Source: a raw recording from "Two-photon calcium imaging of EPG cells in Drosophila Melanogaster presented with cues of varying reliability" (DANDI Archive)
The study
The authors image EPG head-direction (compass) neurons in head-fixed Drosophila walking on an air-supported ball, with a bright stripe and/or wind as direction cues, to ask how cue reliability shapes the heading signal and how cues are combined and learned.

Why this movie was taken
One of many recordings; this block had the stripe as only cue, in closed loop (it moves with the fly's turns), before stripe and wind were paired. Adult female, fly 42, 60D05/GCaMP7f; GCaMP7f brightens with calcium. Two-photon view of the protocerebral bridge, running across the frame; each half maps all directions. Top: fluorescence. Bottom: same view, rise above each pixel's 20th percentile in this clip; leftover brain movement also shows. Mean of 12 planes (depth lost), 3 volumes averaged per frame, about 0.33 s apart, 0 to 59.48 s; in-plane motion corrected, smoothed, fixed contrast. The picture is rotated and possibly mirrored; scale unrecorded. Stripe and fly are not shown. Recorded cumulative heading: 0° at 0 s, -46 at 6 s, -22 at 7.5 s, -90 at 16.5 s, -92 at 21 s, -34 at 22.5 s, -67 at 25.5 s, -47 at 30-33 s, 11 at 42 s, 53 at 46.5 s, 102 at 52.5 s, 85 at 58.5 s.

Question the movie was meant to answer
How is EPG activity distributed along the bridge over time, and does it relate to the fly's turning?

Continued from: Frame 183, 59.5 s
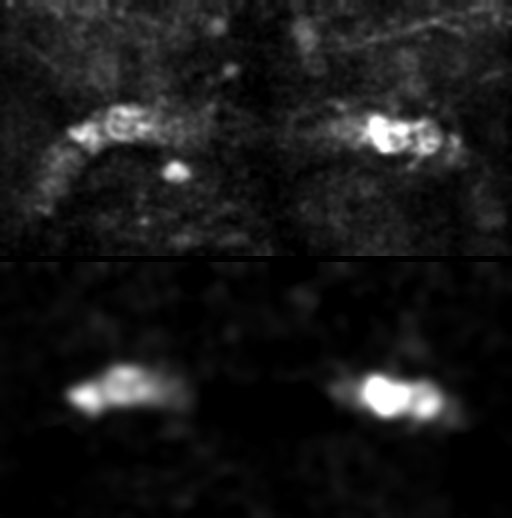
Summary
EPG neurons represent heading as one bump of activity on a ring, and the bridge carries a copy in each half. In other work, local excitation and broad inhibition sustain the bump, self-motion shifts it, and visual input anchors it.

Calcium starts weak and broad at 0 s. For most of the next 49 s the paired bump stays near the map's wrap-around seam. It moves between one side (first half's lateral tip, second half's medial stretch) and the other (first half's midline patches, second half's tip), or straddles both. Between 6 and 14 s it crosses about once a second. It holds one side from 14.1 to 18.3 s, while heading falls to -90°, and crosses by 18.6 s as heading rises.

The signal fades from 28.8 to 34.0 s while recorded heading is steady, then recovers by 34.6 s. The bump crosses strongly at 40.9–42.5 s with a turn, then slips back from 43.5 to 45.4 s while heading keeps rising. At 49.7 s activity spreads, hesitates, and by 53.3 s re-forms opposite the seam. It holds there to 59.5 s, with two small excursions.

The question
Yes, with limits. EPG activity usually forms two matching peaks, one per half, that shift together and re-enter at the opposite end of each half (18.6, 22.2, 42.5 and 54.6 s). It is sometimes broad, as at 0, 20.9 and 49.7 s.

The bump relates to turning for most of the minute. Rising heading carries it from the first half's tip over the seam to the midline patches; falling heading brings it back. From 6 to 43 s, all eight recorded changes of 15° or more go with a net bump shift of the expected sense when position is read about 0.3 s after each heading value. From 9 to 43.5 s the offset between bump and heading varies by only about 17° (standard deviation), against 31° for the bump alone. Another fly of this study, turning steadily through two revolutions, shows the same relation much more cleanly. The offset then slips between 43.5 and 52 s and is steady again to the end, about 50° from its earlier value. Many quick reversals (10–14, 22.9, 24.8 and 28.8 s) have no matching recorded turn. Timing alone cannot separate self-motion from stripe input as the cause.

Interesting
1. The offset slips between 43.5 and 52 s: the bump drifts back against a sustained turn, flattens at 49.7 s and re-forms across the ring. Weak calcium also filled the middle glomeruli before relocations at 20.9 and 24.2–24.5 s. The compass probably lost and re-established its tie to the stripe; I am fairly confident of the slip, less of the cause. Faster imaging without volume averaging would separate flattening from a fast sweep, and jumping the stripe would test anchoring.

2. Many crossings overshoot: the bump shifts by roughly 70–100° while sampled heading changes by 10–20°, then often swings back within a second. Brief turns between the 1.5 s samples, or weak damping in the ring, could do this. Decoding bump position in every volume against full-rate heading, with the stripe on and off, would decide.

3. The bump fades for about 5 s while heading stays at -47° from 30 to 33 s, and returns on its earlier side. EPG gain probably falls when the fly stops, while heading memory survives; a second fly of this study also shows a fading bump during long steady heading. I am confident of the fade, moderately of the cause. Ball speed would test it; because surrounding tissue dims by about a tenth, a calcium-independent fluorophore should exclude focus changes.

